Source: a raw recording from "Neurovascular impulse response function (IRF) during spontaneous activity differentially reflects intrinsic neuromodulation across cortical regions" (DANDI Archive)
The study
The authors use widefield imaging through cranial windows over the dorsal cortex of awake, head-fixed mice to follow population calcium, a neuromodulator sensor and haemoglobin together, with pupil, whisking and body movement as arousal measures. They ask whether the coupling between neuronal activity and blood changes depends on neuromodulation.

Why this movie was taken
It is one of many resting-state recordings; nobody chose it for what it shows. Female Thy1-jRGECO1a mouse Thy1_301, implanted cannula, window over one hemisphere, no stimulus or drug stated. Left: neuronal calcium (jRGECO1a). Middle: norepinephrine (GRAB-NE). Right: total haemoglobin (blood volume; dilating vessels brighten). Same field, anterior up; the picture may be mirrored. Grey is each pixel's clip median, brighter is more, so constant differences between places are removed. Clip 0-54 s, 181 frames, 0.3 s apart; in the middle and right panels every second frame is interpolated. Single cells are not resolved. Fluorescence was corrected for haemoglobin absorption, but vessel artefacts can remain; motion and bleaching were not corrected for the clip. Black is outside the exposed cortex. No scale. Pupil was mostly 15-20% of eye diameter (recording median 16), ending at 13%.

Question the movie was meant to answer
During spontaneous activity, how do calcium, norepinephrine signal and blood volume vary over time and across the cortex, and how are they related?

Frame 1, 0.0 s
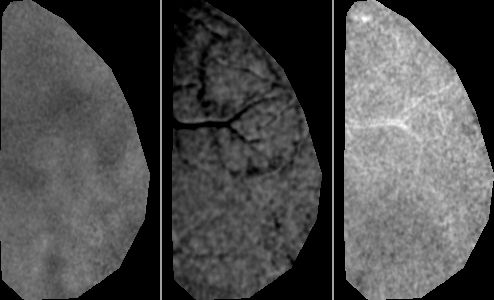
This is the dorsal cortex of one hemisphere in an awake mouse. Its excitatory, largely pyramidal neurons carry jRGECO1a, so calcium reports pooled firing and dendritic and axonal activity. GRAB-NE reports extracellular norepinephrine, supplied by widely branching locus coeruleus axons. Active neurons and neighbouring cells normally release signals that relax arteriolar muscle, and blood volume rises a second or so later. Norepinephrine can oppose this by constricting vessels through adrenergic receptors, while also changing neuronal excitability. The recording asks how these influences combine without a stimulus.

The clip opens with haemoglobin about 0.5 uM above its median over most of the cortex except posteriorly, and GRAB-NE about 1% below; bleaching would bias early frames the other way. One branching surface vessel, probably a vein because its thick trunk reaches the midline, is both brightest in haemoglobin and darkest in GRAB-NE. Residual haemoglobin absorption gives such a mirror image, so the tissue between vessels is the better guide. Calcium is modestly below median, with patchy dips in frontal-lateral and medial areas, so no cortex-wide burst is under way. The high blood volume may follow earlier activity or reflect weak noradrenergic constriction; one frame cannot decide. The pupil, 17% of eye diameter, is close to this recording's median of 16, so arousal is ordinary for this animal.

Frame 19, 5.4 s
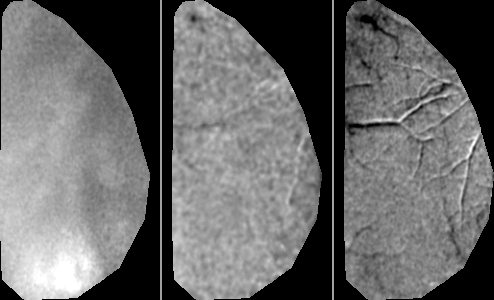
Posterior cortex, probably visual areas, swings between collective silence and activity while other areas follow their own pattern. Calcium there falls deeply at 0.9 s, recovers by 1.8 s and dips again at 2.7 s. At 3.3 s medial and lateral networks burst together while posterior neurons barely join, and at 5.4 s the posterior network peaks with medial cortex, leaving lateral cortex relatively quiet. Such alternation fits synchronised pauses and bursts in pyramidal networks, perhaps thalamocortical, though membrane states are not measured.

GRAB-NE shifts almost uniformly, as diffuse noradrenergic supply predicts: about 1% above median at 1.8 s, below it at 3.0 s, and 1% above again at 4.8-5.4 s. Calcium is up too, and recorded body movement is the highest so far (2.9 mV at 4-6 s; recording median 1.1), so a small arousal is possible. GRAB-NE is only about 0.2% higher over the posterior burst, which itself exceeds the cortical mean by 2.7%; the 3-9% spill of jRGECO1a into a GRAB channel measured in a similar microscope would suffice (PMC11177117). Haemoglobin also falls and rebounds within about a second, rather fast for arteriolar tone alone, so pulsation or residual artefact may contribute. Paired light and dark vessel edges at 5.4 s indicate brain movement, not dilation. Any blood response to the burst would come later.

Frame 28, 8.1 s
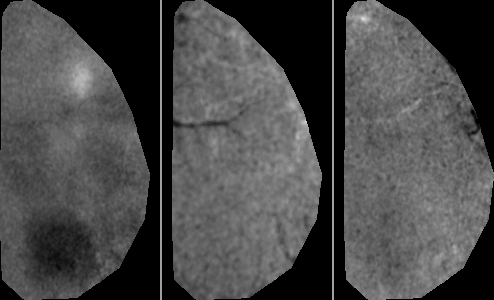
Posterior cortex keeps alternating between shared activity and silence. As its 5.4 s peak shrinks the burst stays broad: at 6.0 s about 70% of the cortex, most strongly medial, is still well above median. Posterior calcium then sinks at 6.6 s, recovers by 7.5 s and drops steeply at 8.1 s in a rounded patch. So sharp a drop suggests many pyramidal neurons pause together, probably through recurrent or thalamocortical coupling. Meanwhile a small frontal-lateral area, faintly raised at 7.8 s, becomes active as posterior cortex falls silent, so local networks are not sharing one rhythm.

Medial blood volume stands 0.4-0.5 uM above the rest of the cortex at 6.0-6.6 s, about a second after medial firing rose, a possible local dilation; posterior cortex shows no such rise then. At 7.2 s haemoglobin falls by about 1.3 uM across the cortex within 0.6 s as GRAB-NE brightens along vessels. Emptying this fast is implausible, so movement or imperfect absorption correction probably dominates. Between vessels, however, GRAB-NE has stayed about 1% above median since 4.8 s, along with raised calcium, and returns only by 7.8 s. That plateau after a body movement leaves room for a modest norepinephrine rise, though the sensor signal alone cannot prove it.

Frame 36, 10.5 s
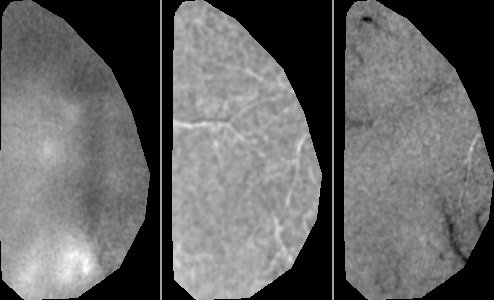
Cortical networks take turns here rather than sharing one rhythm. While posterior neurons stay silent at 8.4 s, lateral cortex, probably somatosensory, bursts and is quiet again by 8.7 s. Posterior calcium recovers at 9.0 s but sinks again at 9.9 s. Medial cortex becomes active by 10.2 s and a strong posterior burst follows at 10.5 s, with frontal and lateral areas quieter. The order could reflect spread through cortical connections or shared thalamic drive.

At 9.6 s blood volume takes on the pattern calcium had 1.2 s earlier: relatively low posteriorly, where neurons had been silent from 8.1 to 8.7 s, and relatively high laterally, where they had burst. By 10.2 s the differences have mostly gone. This is the first clear sign of neurovascular coupling in the clip: less firing, less dilating drive, and the reverse.

At 9.0 s GRAB-NE again jumps as haemoglobin falls, along vessels, largely reversing by 9.6 s, so artefact remains likely. At 10.2-10.8 s, however, GRAB-NE is raised by over 1% between vessels while haemoglobin is near its median. Calcium is high as well and the animal moves more than usual (2.7 mV at 10-12 s), so a modest, widespread norepinephrine rise is possible.

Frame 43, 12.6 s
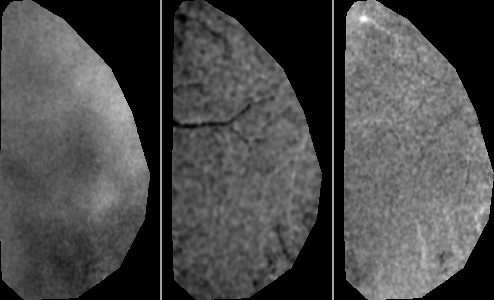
The posterior network holds this burst longer than the one at 5.4 s: pooled calcium stays raised through 11.4-12.0 s, weakens by 12.3 s and falls silent by 12.6 s. Meanwhile activity breaks into changing lateral and frontal-lateral patches. At 12.0 s it forms a curved band, perhaps along borders between sensory areas. As posterior neurons fall silent, lateral cortex remains active, so alternation between regions continues, probably through cortical or thalamic connections.

Posterior haemoglobin is higher than anterior by 11.4 s, roughly a second after the burst. This fits activity-driven dilation and complements the earlier dip after silence, though one episode cannot establish coupling. A brief cortex-wide fall at 12.0 s again looks largely artefactual.

GRAB-NE declines between vessels from about 1.1% above median at 10.8 s to below it at 12.6 s. Norepinephrine may have ebbed, but mean calcium also swings from well above to below its median over the last of these samples, and the dark vessels at 12.6 s mark residual absorption or movement, so the fall cannot be assigned to release alone.

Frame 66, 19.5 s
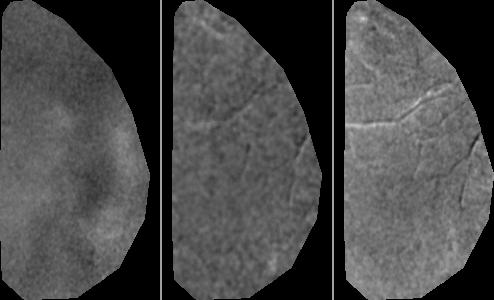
Cortical networks keep exchanging activity. A modest posterior rise at 13.8 s, alongside two lateral, probably somatosensory, foci, gives way at 15.0-15.9 s to a deep posterior silence. During it, at 15.6-15.9 s, lateral cortex bursts beside the silent area and is quiet again by 16.2 s. At 17.1 s the posterior edge and a posterior-lateral band are active together, perhaps visual and neighbouring sensory areas linked by cortical or thalamic input; at 17.4 s posterior neurons pause again, and a frontal-lateral burst follows at 17.7 s. By 18.3-19.5 s activity is weaker and mainly medial and along the lateral margin, around a quiet lateral patch.

Blood volume gives little support for local coupling here. Posterior haemoglobin is relatively low at 14.4-15.0 s, which is before the deep silence could have acted, and it has nearly rejoined the rest of the cortex by 16.2 s, when a loss of drive should show. No posterior rise stands out after the weak 17.1 s activity.

GRAB-NE and haemoglobin keep no fixed relation: they move oppositely at 14.4 and 18.0 s, but both are raised at 17.4 s and both low at 18.6 s. That argues against steady noradrenergic constriction shaping these swings; movement and residual absorption probably contribute.

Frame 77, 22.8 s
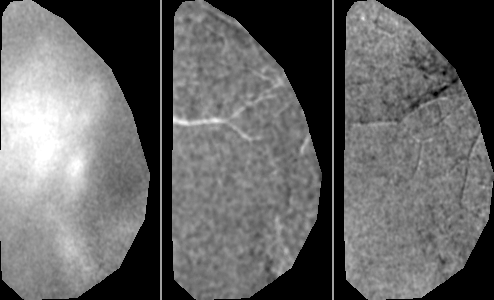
Cortical activity gathers into progressively broader bursts, now centred medially rather than posteriorly. At 19.8-20.1 s posterior neurons fall into deep silence, and by 20.1 s a curved lateral, probably somatosensory, band is active around them. By 20.7-21.0 s the posterior network is active as lateral cortex quietens. Nearly half the cortex then falls silent at 21.3 s, and a frontal-medial burst at 21.6 s lapses by 22.2 s. The strongest medial burst so far follows at 22.8 s, including a compact neighbouring focus, perhaps a limb or trunk representation. Recurrent or thalamocortical drive could recruit these areas. Whisking and body movement are both raised in the 22-24 s average (2.6 mV; recording median 1.1), so a small movement or arousal may accompany the medial burst.

GRAB-NE rises as anterior haemoglobin falls at 21.6 and 22.8 s, reversing in between, with strong vessel imprints, so artefact probably dominates, though these swings also follow mean calcium. A shared optical error may inflate the calcium's broad component, but not its local patches. An anterior-lateral vessel keeps low haemoglobin from 20.4 s; it lies along a branch of the probable vein, so displacement is likelier than arteriolar constriction. Any dilation after the medial burst should come later.

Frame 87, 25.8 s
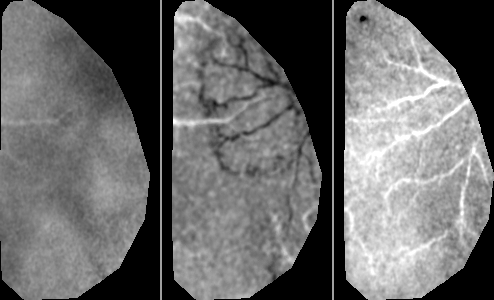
The strongest and broadest burst so far recruits almost the whole cortex, and its arteries then fill, the clearest sign yet of neurovascular coupling. The medial burst continues as a compact frontal-lateral network, perhaps orofacial sensorimotor cortex, fires intensely at 23.4-23.7 s. At 24.0 s medial, frontal and posterior networks are active together, with over 90% of the cortex well above median and only lateral cortex weaker. Posterior neurons peak at 24.3-24.6 s and activity subsides through 25.8 s. Whisking and body movement rise in the 22-24 s average and the pupil widens from 17 to 20% in the next, so a brief arousal probably accompanies the burst.

Haemoglobin rises first anteriorly, along branches entering from the lateral side, by 24.0-24.6 s, then posteriorly by 25.2 s, in the order in which neurons fired. Its mean peaks about 1.5 uM above median at 25.2 s, 1.2 s after calcium. The branches are probably middle cerebral arteries; a transverse vessel, probably a vein, stays dark or unchanged. Their selective rise persists to 25.8 s, favouring arterial relaxation over movement.

GRAB-NE darkens along these arteries, as residual absorption predicts. Between vessels it is modestly raised at 23.4-24.0 s and dips at 25.2 s, too little to show release or withdrawal.

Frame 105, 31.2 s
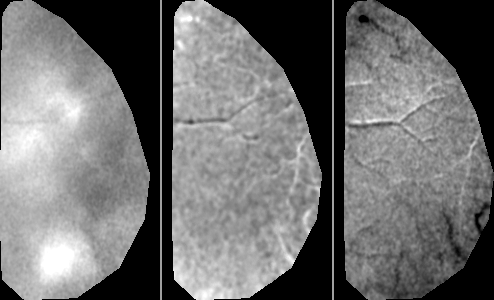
After a long lull, cortical networks fire together again, though less strongly than at 24 s. During the lull posterior neurons switch on and off about once a second: silent at 26.7 s while a medial focus is active, up at 27.3 s, silent at 27.9 s and again at 28.5-28.8 s beside an active lateral patch. By 29.4-30.3 s calcium is low across much of the cortex, apart from small foci and a posterior-lateral band. At 31.2 s posterior, medial and frontal networks are all active, with lateral cortex lagging. Recovery from shared inhibition or common thalamic drive could synchronise such distant areas. The rounded foci do not follow vessels, so they are probably neural.

Blood volume falls from 1.3 uM above median at 25.8 s to 0.8 below at 27.0 s, and the arteries fade over the same second, about a second after firing ended. The fall is faster than arteriolar relaxation alone would suggest, so artefact may add to it. Posterior haemoglobin is lowest at 27.0-27.6 s, as expected after the posterior silence. Posterior haemoglobin is again low at 31.2 s, too early to be this burst's dilation.

GRAB-NE fluctuates between about 0.9% above and below its median, then is raised at 30.6-31.2 s with the burst. Movement also increases in the 30-32 s average, so a small norepinephrine rise is possible.

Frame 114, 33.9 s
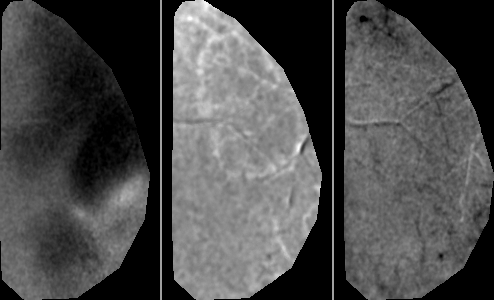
The broad burst recurs once and ends, then lateral cortex swings from active to its deepest silence so far. Posterior calcium drops to about its median at 31.8 s while medial networks keep firing through 32.1 s. At 32.4 s activity again covers about 90% of the cortex, strongest posteriorly, and fades by 33.0 s. Lateral, probably somatosensory, cortex bursts at 33.6 s, yet by 33.9 s it and frontal-lateral cortex are silent, leaving an active band along their posterior border. So fast a drop suggests near-synchronous cessation of pyramidal firing, though a broad optical offset could deepen it.

Haemoglobin rises over most of the cortex and along lateral arterial branches at 31.8 s, stays raised anteriorly through 33.0 s and fades by 33.6 s. Medial firing had been rising since 30.6 s, so this delay fits activity-driven dilation, although vessel edges also shift at 31.8 s.

GRAB-NE shows its longest high stretch so far: between vessels it is 1.3-1.8% above median at 32.4-33.6 s, while the pupil average widens to 19%. A norepinephrine rise with brief arousal is plausible. It outlasts the burst as blood volume falls, as constriction would predict, but fading neural drive explains that fall equally well, and spill of calcium signal or residual absorption may contribute to GRAB-NE.

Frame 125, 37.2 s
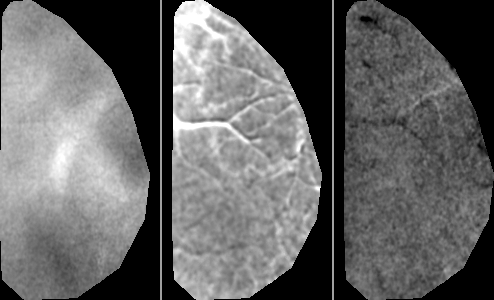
Blood volume now divides as firing did a second earlier, while activity recovers from the lateral silence in pieces and then becomes broad. The silence shrinks toward the lateral margin by 34.5 s while posterior neurons are active, ending in a narrow posterior burst at 35.1 s; they are quiet again by 35.4 s. A frontal-medial focus fires at 36.0 s, then a curved band beside renewed posterior silence at 36.6 s. At 37.2 s medial and frontal networks are active together, strongest in an elongated focus that may be limb or trunk cortex. Its shape follows no vessel, so it is probably neural.

Frontal-lateral tissue holds about 1 uM less haemoglobin than the rest of the cortex at 34.8-35.4 s, after its neurons were silent from 33.9 s, while medial and posterior tissue, where firing had resumed, holds about 0.4-0.5 uM more at 35.4 s. The difference lies between vessels, so it fits lost and renewed dilating drive better than displacement of one vessel.

GRAB-NE dips at 35.4 s, then stays about 1% above median from 36.0 to 37.2 s, with movement at its highest recorded average at 34-36 s (3.1 mV). Release after a brief arousal could accompany the broad calcium rise, but the strong vessel imprint at 37.2 s shows that absorption or movement contributes.

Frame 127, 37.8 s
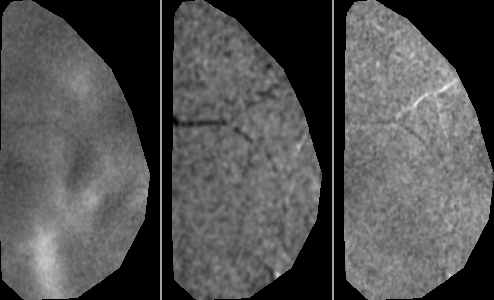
Activity passes from medial and frontal networks to posterior cortex within about half a second. The broad burst collapses by 37.5 s, when neurons along the posterior border of the quiet lateral area and a small posterior group are active. By 37.8 s that posterior focus has lengthened, probably in visual cortex, while a weak frontal-lateral focus appears and cortex just lateral to the former limb or trunk focus falls silent. Cortical connections or staggered thalamic drive could produce this sequence.

GRAB-NE, raised since 36.0 s, is slightly below its median by 37.8 s, as mean calcium also falls. So quick a loss argues against a large norepinephrine release and for shared optical error or movement in much of the last rise.

Haemoglobin recovers across the tissue to about its median, without a clear regional pattern. Its brightest streak follows the anterior branch of the transverse, probably venous, vessel rather than the arteries that filled at 24-26 s. It is therefore not evidence of arterial dilation after the medial burst; any such response would come later.

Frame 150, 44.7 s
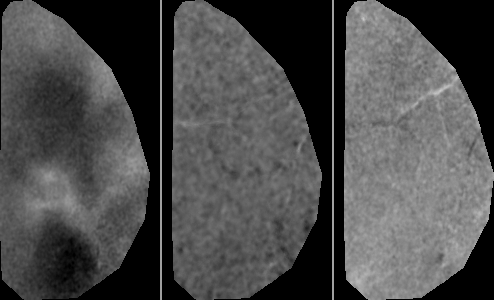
Neural activity sinks across the cortex, and the norepinephrine signal falls with it. At 38.4 s frontal cortex is active as posterior neurons fall silent; they are silent again at 39.0 and 39.6 s while lateral and frontal-lateral cortex bursts, strongly at 39.3-39.6 s. Brief posterior recoveries follow, but at 42.0-43.2 s calcium is low almost everywhere, with 73% of the cortex deeply below median at 42.6 s. Posterior neurons rebound at 43.8 s and are silent again through 44.1-44.7 s, beside an arched medial focus, perhaps trunk or parietal cortex, with frontal-medial cortex quiet too. Reduced common drive to cortex could produce so broad a lull; the pupil average has narrowed to about 15-16%.

GRAB-NE alternates through 40.8 s, then reaches its lowest value so far, 1.6% below median, at 42.6 s, after calcium had already dropped at 42.0 s, and stays 0.6-0.9% low to 44.4 s. Lower norepinephrine would fit lower arousal, though bleaching or spill from calcium could deepen the fall.

Haemoglobin does not mirror this. It is high at 43.2 s, below median at 43.8 s and slightly above at 44.4 s, nearly uniformly. Neither the low GRAB-NE nor the posterior silence therefore has a clear, lasting effect on blood volume.

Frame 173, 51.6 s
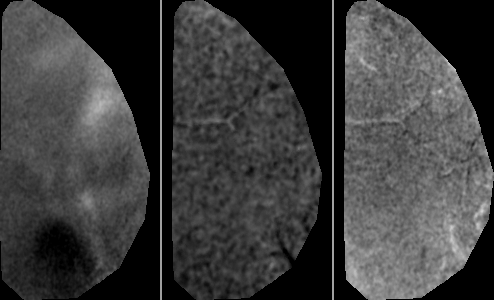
Posterior cortex keeps swinging between silence and firing while average activity stays low and the pupil narrows to 14%. Posterior neurons are silent through 45.9 s, most deeply at 45.6 s when two-thirds of the cortex is well below median and lateral, probably somatosensory, cortex holds the main active focus. They recover by 46.5 s, are silent at 48.0 s, active at 48.6 s and silent again at 49.5 s. A compact posterior focus fires at 50.4 s, and by 51.6 s posterior cortex is deeply silent while a frontal-lateral focus is active.

Blood volume stays modestly high at 46.8-48.6 s, falls by 0.8 uM between 49.8 and 50.4 s, and recovers by 51.0 s. GRAB-NE falls too from 49.8 to 50.4 s in tissue, so a pulse of noradrenergic constriction does not explain the drop; movement or residual artefact may. The scalloped outline in GRAB-NE recurs in one fixed place, so it is not a release zone.

Local coupling is mixed. Frontal-medial haemoglobin is low in a rounded patch at 46.2 s after neurons there had been quiet since 44.7 s, but the deeper posterior silence left no such patch. Posterior haemoglobin is relatively high at 47.4-48.0 s, about a second after the 46.5 s recovery, as delayed dilation predicts.

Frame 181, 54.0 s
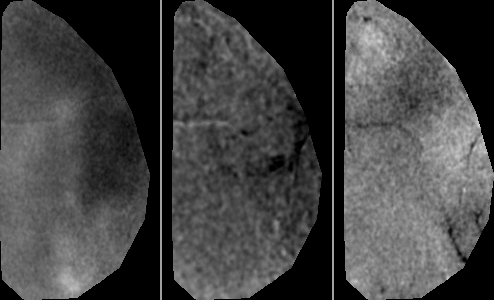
The cortex reaches its quietest state of the clip, yet local bursts still shape blood volume. Lateral, probably somatosensory, neurons burst at 51.9-52.2 s, then calcium collapses across about 90% of the cortex at 52.5 s, the broadest and deepest silence of the clip. Lateral firing returns by 52.8-53.1 s alongside frontal-medial activity, while frontal-lateral neurons remain deeply silent; lateral neurons are silent again by 53.4-54.0 s.

Lateral haemoglobin stands about 0.5 uM above the rest of the cortex from 52.8 to 54.0 s, beginning 0.6-0.9 s after the first burst and persisting beneath the final silence. Frontal-lateral haemoglobin falls to 0.7 uM below the rest by 54.0 s, after more than a second of local silence, and the 54.0 s map roughly repeats calcium at 53.1 s. This favours delayed arteriolar responses over signal crosstalk. The bright streak at 52.2 s follows a branch of the probable vein, so it is not arterial dilation.

GRAB-NE falls to its lowest value, 2% below median, at 52.8 s and stays low, without matching the haemoglobin pattern. The pupil is also at its smallest, 13%, and movement is slight. Falling noradrenergic tone with falling arousal is plausible, but spill from the collapsing calcium signal and bleaching could add to it.

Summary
Pyramidal networks in this resting mouse cortex fire and fall silent in regional patterns that change within fractions of a second, probably through cortical and thalamocortical connections. Posterior neurons, probably visual, burst at 5.4 and 10.5 s and are silent at 12.6 and 15.0-15.9 s. The broadest burst, at 24.0 s, covers over 90% of the exposed cortex, with later ones at 31.2 and 32.4 s. Activity then sinks, with broad lulls at 42.0-43.2 and 45.6 s and the deepest, over about 90% of the cortex, at 52.5 s.

Active neurons normally relax arterioles, and blood volume here follows: after the 24.0 s burst probable arteries fill and haemoglobin peaks 1.2 s later. Once cortex-wide swings are removed, local haemoglobin follows local calcium by about 0.6 s (mean correlation about 0.34, near zero by 3 s), as in another recording of this mouse. Locus coeruleus axons supply norepinephrine widely, and GRAB-NE mostly shifts cortex-wide, rising and falling with mean calcium (correlation 0.65) and pupil (0.71). It is highest at 32.4-33.6 s and lowest at 52.8 s.

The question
The movie answers partly. Calcium varies regionally and fast (8.4, 39.3, 52.2 s). Haemoglobin mixes abrupt cortex-wide swings, some too fast for vessels (7.2, 9.0 s), with smaller regional changes that track calcium (9.6, 24-26, 34.8-35.4, 54.0 s). This delayed local coupling is modest but present across the clip, weakest at 13-22 s. GRAB-NE and haemoglobin oppose each other only weakly at one instant (correlation -0.18), with no sustained opposition. GRAB-NE cannot be read simply as norepinephrine: jRGECO1a can add 3-9% to a GRAB channel (PMC11177117), which may explain its faint local patches though not all its cortex-wide link to calcium; widefield GRAB-NE responses elsewhere resembled those of plain GFP (PMC12119086); and mutant-sensor fluorescence in a control mouse also followed pupil. With no manipulation in this recording, whether norepinephrine changes the coupling remains unanswered. In this mouse after noradrenergic blockade, one clip shows a slower local blood response, peaking near 4 s, but its calcium is slower too.

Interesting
1. Posterior silence sometimes coincides with lateral bursts (8.4, 15.6, 39.0, 52.2 s), but overall the two areas are weakly positively correlated (0.26), so they are loosely coupled rather than true alternators. Switching thalamic drive or local inhibition could explain this. The pattern is fairly certain, the mechanism is not. Lagged correlations over all recordings, with thalamic silencing, would test it.

2. Local silence may lower blood volume: posterior haemoglobin is low at 9.6 s, and frontal-lateral haemoglobin at 34.8-35.4 and 54.0 s, each about a second or more after neurons fell silent. Ongoing firing could thus maintain arteriolar dilation. Moderately sure, because the deep posterior silence at 44.1-45.9 s had no such effect. Averaging blood volume around spontaneous silences, or briefly silencing pyramidal cells optogenetically, would test it.

3. Calcium, GRAB-NE and pupil rise and fall together over seconds and all sink in the last 14 s, while average blood volume does not. Arousal may set cortical activity and norepinephrine together without setting blood volume. Low to moderate confidence, since spill, bleaching and haemoglobin correction could link the sensors. Repeating this with mutant sensor in jRGECO1a mice would test it.

4. Probable middle cerebral artery branches brighten together at 24.6-25.8 s while a probable vein does not. Dilation conducted along the arterial wall is possible, but the burst itself was nearly cortex-wide, so shared local drive may suffice. Low confidence. Two-photon diameter measurements at several branch points, after a focal burst, would distinguish these.

